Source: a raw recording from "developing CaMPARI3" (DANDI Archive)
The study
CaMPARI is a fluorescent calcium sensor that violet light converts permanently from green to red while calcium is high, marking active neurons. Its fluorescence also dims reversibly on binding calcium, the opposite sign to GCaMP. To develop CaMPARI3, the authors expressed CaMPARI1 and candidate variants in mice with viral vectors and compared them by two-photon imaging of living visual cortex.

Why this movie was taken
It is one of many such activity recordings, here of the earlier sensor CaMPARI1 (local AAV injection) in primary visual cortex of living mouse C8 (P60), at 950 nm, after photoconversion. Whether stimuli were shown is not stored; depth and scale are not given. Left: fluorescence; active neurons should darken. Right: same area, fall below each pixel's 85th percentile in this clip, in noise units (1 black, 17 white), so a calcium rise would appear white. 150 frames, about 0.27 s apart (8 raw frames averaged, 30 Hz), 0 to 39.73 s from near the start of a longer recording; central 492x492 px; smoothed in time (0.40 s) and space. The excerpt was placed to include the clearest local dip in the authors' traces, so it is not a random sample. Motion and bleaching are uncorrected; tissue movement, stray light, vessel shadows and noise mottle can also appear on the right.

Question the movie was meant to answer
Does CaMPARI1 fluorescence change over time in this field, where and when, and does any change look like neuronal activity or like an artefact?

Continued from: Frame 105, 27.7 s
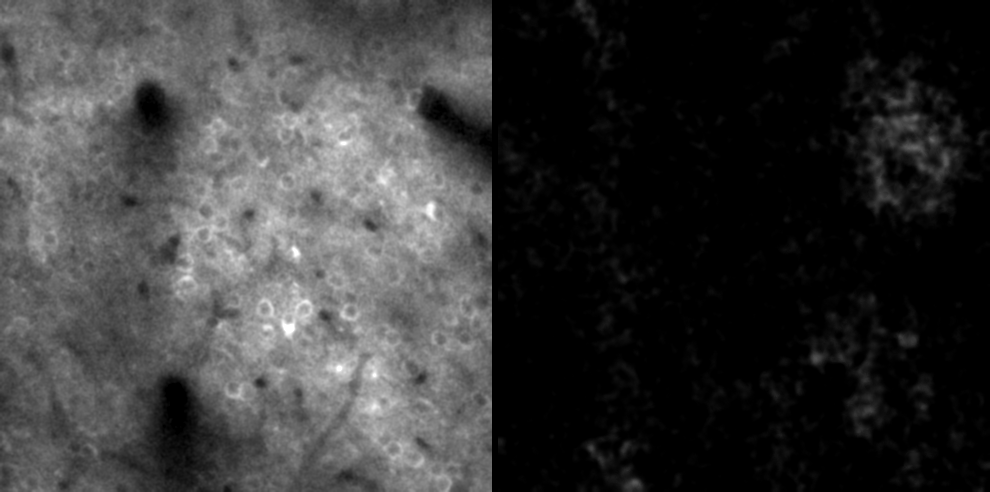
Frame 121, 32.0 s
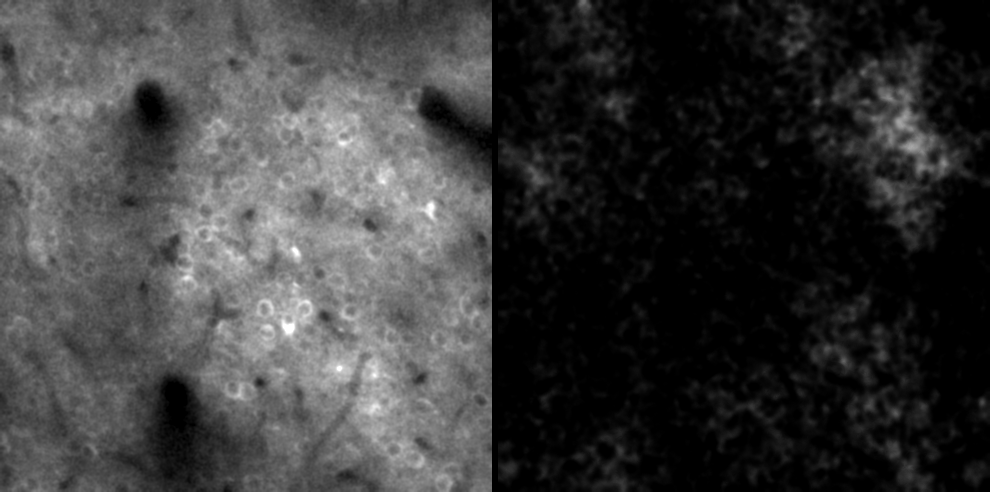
Two lower-right neurons are active on different schedules, then clear their calcium and let CaMPARI1 brighten again. One, a ring-shaped soma near the lower edge, probably fires briefly: its dip is absent at 27.7 s, clear by 28.8 s, strongest at 29.1 to 29.9 s with a loss of about 16%, and weak by 31.2 s. The other, the compact cell left of the long-dim lower-right soma, has stayed dim throughout. It deepens slightly to about 10% at 29.6 s and recovers only after 30.4 s, which suggests prolonged rather than renewed firing. The long-dim soma itself recovers at nearly the same time, regaining its bright level between 30.1 and 31.2 s, about twelve seconds after it first dimmed. Few other somata respond, so this is sparse activity.

The upper-right patch persists. A compact spot inside it strengthens at 29.1 to 29.9 s, but I cannot confidently separate a neuron from the patch. By 32.0 s the patch has extended downward while weak dimming returns across much of the field without soma outlines. Single-cell firing does not explain so broad a change; neuropil activity, a blood-vessel response and a brightness change remain possible.

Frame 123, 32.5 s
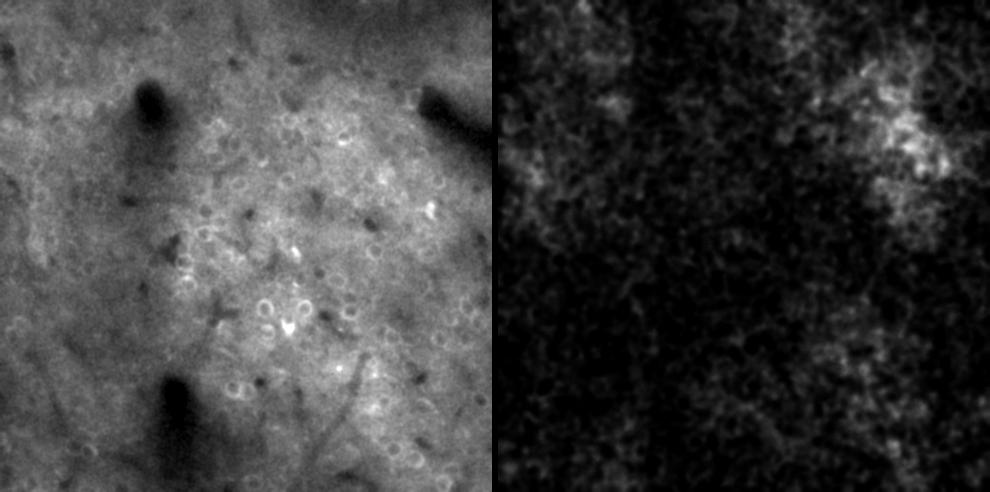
The labelled tissue dims together, with no clear new round of somatic firing yet. Weak dimming already present in patches at 32.0 s spreads within half a second across most of the field, doubling the loss from 1.5 to 3%, including in areas with few distinct somata. Separate neurons rarely take up calcium so uniformly without individual cells standing out, so the signal is not somatic. It begins roughly 12 s after the previous field-wide fall started, which makes a chance brightness fluctuation less likely and a shared, repeating drive more so. That drive could act through calcium in the neuropil or through blood vessels: in mouse visual cortex, gratings lower even GFP fluorescence, probably because blood absorbs light (PMC12119086). The weaker signal around the upper-left vessel fits either, because vessels contain no sensor.

The upper-right patch keeps its shape and strengthens, so at least part of its rise may be this shared change. At its lower right end, above the filled cell, a partial ring sharpens by 32.3 s and persists. It could be calcium dimming CaMPARI1 in one soma's cytoplasm, but it is hard to separate from the patch. A soma-sized dip left of the upper-left vessel, in a neighbour of the cell that dimmed there at 22.9 s, barely outpaces its surroundings, so firing there is uncertain.

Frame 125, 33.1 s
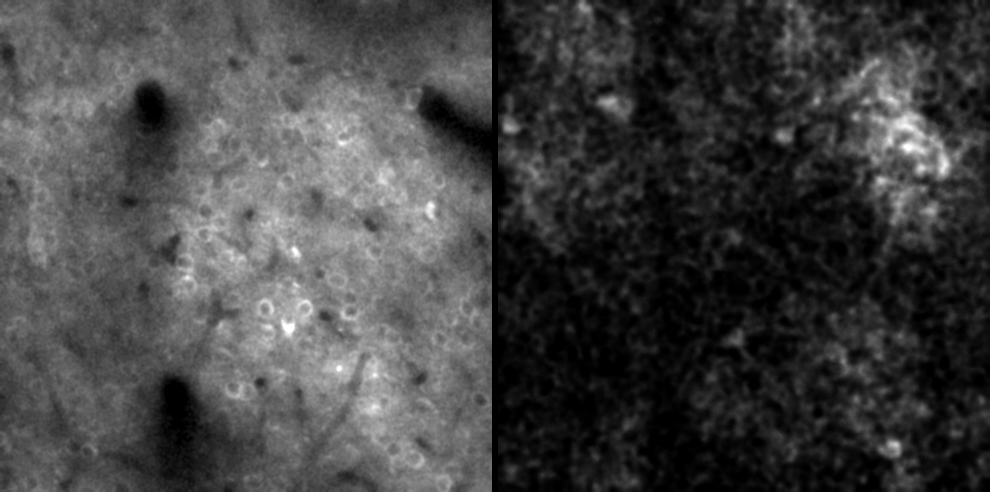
Several separate neurons probably begin to take up calcium as the field-wide dimming reaches about 4%. The soma left of the upper-left vessel, which I had called uncertain, strengthens through 32.8 s and now clearly outpaces its surroundings, so firing is more likely there. A compact dip in the upper central field sharpens over the same half second, a spot near the left margin becomes distinct only by 33.1 s, and a soma near the lower edge, at lower right, also strengthens. These cells are 11 to 14% below their bright level. Such local, staggered onsets fit calcium binding CaMPARI1 in individual cells better than a brightness change, but their recovery has yet to be seen. The left-margin cell now dims during a field-wide fall for the third time, as if it shares the drive behind it.

The upper-right patch stays in place while curved streaks sharpen within it, and the partial ring at its lower right end persists. The tissue there shifts by less than a pixel, so movement is an unlikely cause of the patch; a shadow, a change in depth or neuropil activity remain possible. A thin line below the patch could be a dendrite or a capillary edge.

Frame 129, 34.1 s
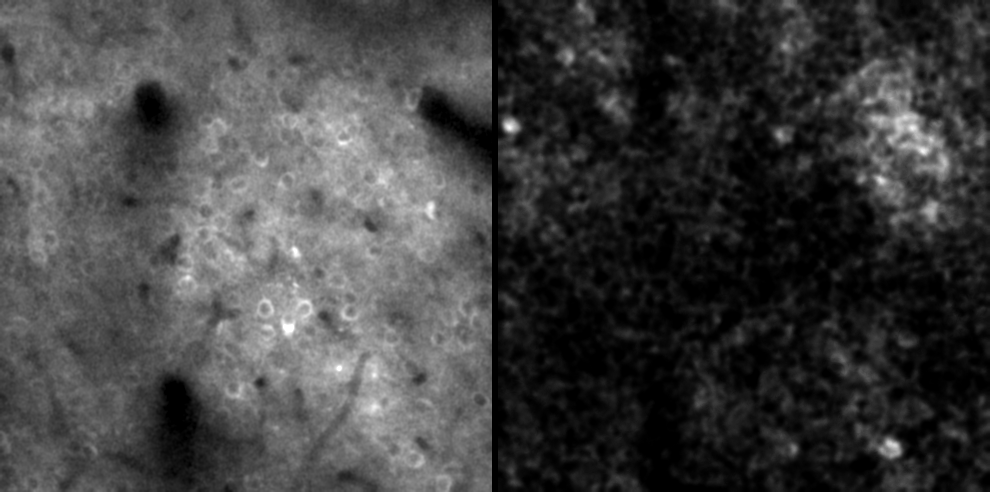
Separate neurons are probably taking up calcium on their own schedules while the field-wide dimming passes its low point. The left-margin cell and the lower-right soma near the lower edge both strengthen to about 33.6 s, when the field is dimmest, and keep most of their dip at 34.1 s as the surroundings start to brighten, which supports calcium binding to CaMPARI1 in those cells. The upper-central cell and the soma left of the upper-left vessel weaken only slightly, from about 13% to 11% below their bright level. The upper-left soma above that one emerges by 33.6 s; like the left-margin cell it had dimmed near 11 s and 23 s, so the two now appear together for a third time.

The upper-right patch loses its sharp streaks and partial ring, and the thin line below it disappears by about 33.9 s. Fading along with the diffuse dimming, these fine structures do not behave like one soma and its dendrite. Within the patch, the compact soma I had called uncertain near 18.7 s stands out more, but only about 3% beyond its surroundings. The filled cell nearby also dims, as it did near 23 s; with no matching displacement, a second calcium rise there is plausible.

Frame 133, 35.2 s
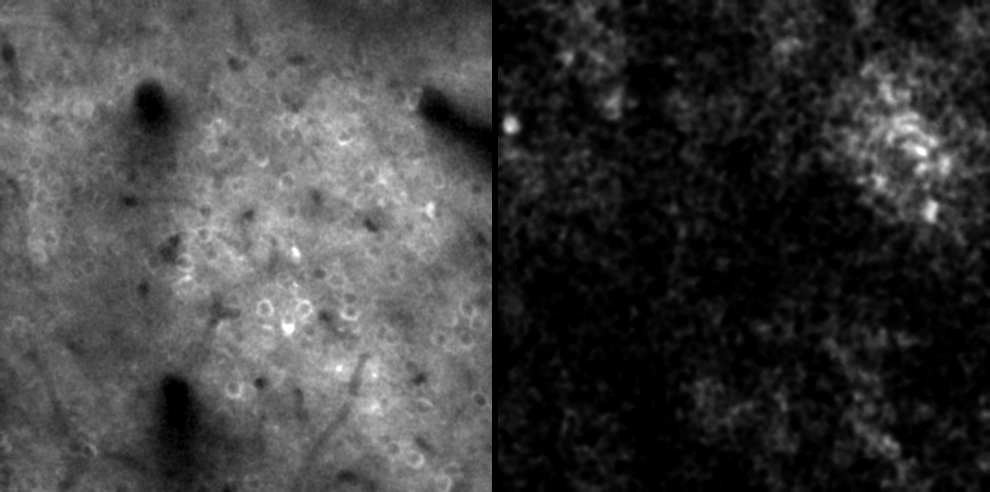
Two neurons begin to clear their calcium, letting CaMPARI1 brighten again, while others stay active. The soma near the lower edge, at lower right, weakens from about 15% below its bright level at 34.1 s to 10% at 35.2 s, and the upper-central cell recovers by about half, to 7%, and merges into its background. With their onsets near 33 s, these partial recoveries strengthen the case for firing. The left-margin cell barely changes, and the upper-left soma and the soma left of the upper-left vessel also stay dim, at about 11%, so their calcium probably remains raised or their sensor is slow to unbind.

The surrounding tissue brightens slightly, which may add to both recoveries. Against that trend, the filled cell near the right margin dims further, to about 12%, and becomes sharply outlined by 34.7 s. Calcium entry fits this better than sideways movement, because the loss is several times what a sub-pixel shift would cause. Curved bands sharpen in the patch above it at the same time, so a local change in depth still cannot be excluded. The compact soma at the patch's lower left changes too little to confirm firing.

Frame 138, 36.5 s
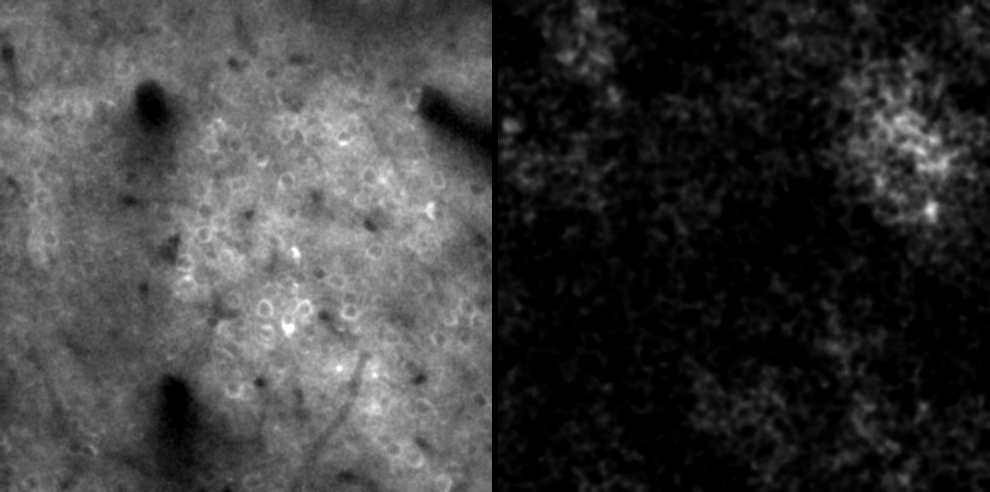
The left-margin neuron is probably clearing its calcium, returning CaMPARI1 to its bright state. It stays about 14% dim to 35.5 s, weakens from 35.7 s and is only a faint trace on the display by 36.5 s, although its fluorescence is still roughly 9% down. With onset and the start of recovery now seen at a fixed position, firing is the best explanation. The upper-left soma follows a similar course, deepening to about 13% near 35.7 s before it too begins to recover. The lower-edge soma fades into weak local mottle, so cells active together near 33 s recover at different times. No other soma shows a clear new dip.

The filled cell near the right margin is about 14% dim to 36.3 s and then recovers only a little. Its timing resembles that of the left-margin and upper-left cells, as it did near 23 s, which favours a calcium signal, and it outlasts the sharp bands above it. In the upper right those curved bands lose sharpness by 36.0 s and the patch weakens slightly as the field brightens. The compact soma at the patch's lower left also fades slightly, too little to confirm firing.

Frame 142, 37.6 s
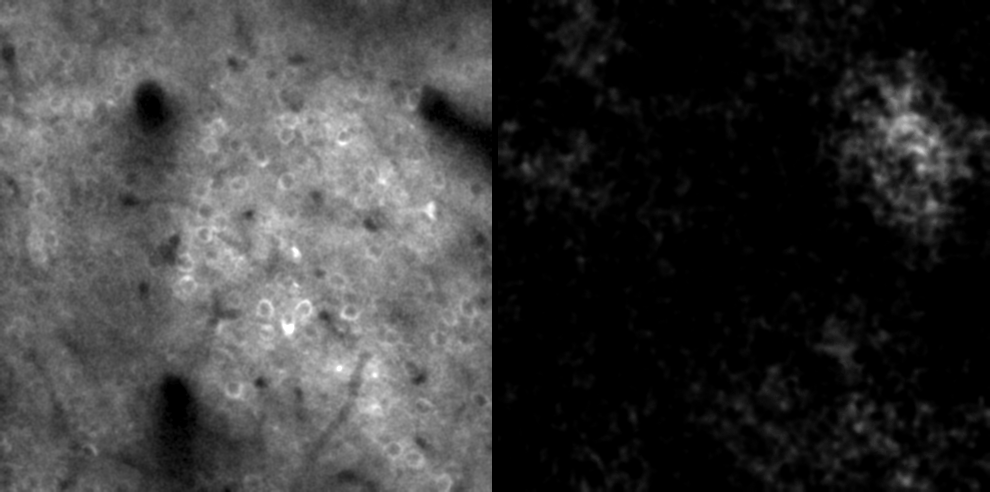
Most of the labelled neurons are now near bright baseline, with no clear new firing. The left-margin neuron merges into weak mottle, though its fluorescence is still about 6% down, so calcium clearance or sensor unbinding is not quite complete. The compact soma at the lower left of the upper-right patch no longer stands out, but its earlier dip was too small to confirm as firing. Weak dimming disappears across the centre, including between somata, so the diffuse signal recovers with the cells, as it did after 24 s; quieter neuropil, recovering blood vessels or a brightness change could each produce this.

The filled cell near the right margin stays dim to 36.8 s, then recovers quickly, barely exceeding its surroundings by 37.3 s. Calcium clearance fits this reversal, with a shift in depth the main remaining alternative. Meanwhile the patch above it persists and its curved bands become clearer arcs, so cell and bands do not change together. The arcs are wider than a soma and cross several cells beside the upper-right vessel, so a shadow or local focus change explains them better than somatic firing.

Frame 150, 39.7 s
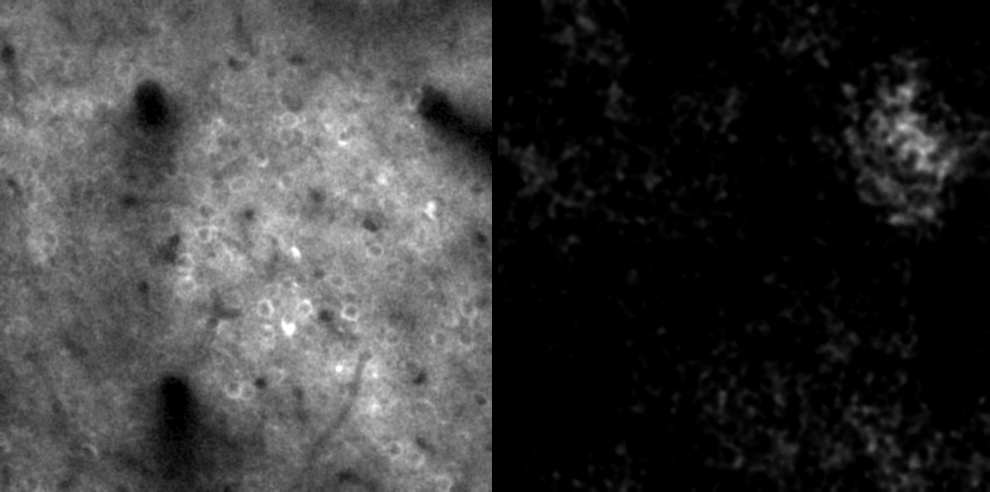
The neurons stay quiet to the end of the clip: no soma takes up enough calcium to stand out, and the filled cell near the right margin no longer dims apart from its surroundings. The small local patch in the lower right fades by 39.5 s, leaving weak mottle without cell outlines.

The upper-right patch persists about 10% below its starting level, with its lower end retracting and the arcs inside it rearranging. It is deepest beside the tip of the upper-right vessel and still crosses many cells without following their rings, so a vascular shadow or local focus change remains likelier than somatic firing. Neuropil activity is not excluded.

Overall, CaMPARI1 does report reversible dimming in single neurons. The strongest cases are the compact cell at 4 to 8 s and the neuron left of centre at 21 to 26 s, which lose about 18 to 20% at fixed positions and recover. The left-margin and upper-left cells each dim near 10, 23 and 34 to 36 s. The whole field falls by 2 to 4% in the same three periods, about 12 s apart, so the diffuse dimming is not random drift, although its source, neuropil, blood vessels or brightness, stays open.

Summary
Neurons in this living visual cortex carry CaMPARI1 mainly in their cytoplasm. When a cell fires, calcium enters and binds the sensor, which dims; as calcium is cleared and the sensor unbinds, it brightens again. Here single neurons lost about 10 to 20% of their fluorescence, mostly for one to several seconds, while most neighbours stayed bright.

Scattered cells dimmed almost together at 4 to 5 s and mostly recovered by 8.5 s. A staggered bout followed at 8.5 to 13 s, then single cells in turn at 14 to 20 s. Another near-synchronous group began near 21 s, led by the neuron left of centre, which recovered by about 26 s. One lower-edge soma dimmed at 28.5 to 31 s, and several separate cells at 33 to 37 s. Most somata were quiet by the end.

Three of these bouts, at about 10, 21 to 24 and 33 to 36 s, coincided with a dimming of the whole field by 2 to 4%, whose falls began about 12 s apart. An upper-right patch beside a vessel also darkened slowly throughout and did not follow cell outlines.

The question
Largely answered. CaMPARI1 fluorescence does change. The best evidence for neuronal activity is the compact cell right of the brightest filled cell (4 to 8.5 s) and the neuron left of centre (20.5 to 26 s; a ring throughout). The left-margin and upper-left cells dimmed in all three field-wide bouts. The filled cell near the right margin probably carried calcium signals too, because sideways movement stayed below a pixel and could not produce its 15% loss; a shift in depth is not excluded. Weaker dips are probable at best.

The field-wide dimming is not random drift. Five CaMPARI1 recordings from three mice show such falls on a cycle of about 12 s, in step with the start of each recording. Earlier work on this sensor family showed gratings for 4 s followed by 8 s blank (PMC6202339), so a repeating visual stimulus is likely, but its timing is not stored. The diffuse signal could be neuropil calcium, since V1 neuropil responds reliably to gratings (PMC5519560), or light absorbed by blood, since gratings also lower GFP fluorescence (PMC12119086). Resting bright somata and neuropil fall by nearly the same fraction, which does not decide between these or a brightness change. The upper-right patch looks more like a vascular shadow or focus change.

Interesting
1. The left-margin and upper-left cells dimmed together near 10, 23 and 34 to 36 s, possibly as part of an ensemble driven by the same input. Their shared timing is better than expected after shifting one trace in time, but three episodes are few. Test it across the full recording with stimulus times.

2. Recovery differed between cells: many took one to three seconds, but the lower-right soma stayed dim from about 18.5 to 30.5 s, first strongly, then at half depth. It may fire longer or clear calcium slowly. The difference is fairly sure, its cause unknown. Record a cell's spikes during imaging, or compare decay after matched evoked spikes across cells.

3. The field-wide dimming mixes with every somatic signal in the three bouts. Image a calcium-insensitive marker at the same time: blood or brightness should dim both, neuropil calcium only the sensor. The same test would settle the upper-right patch.

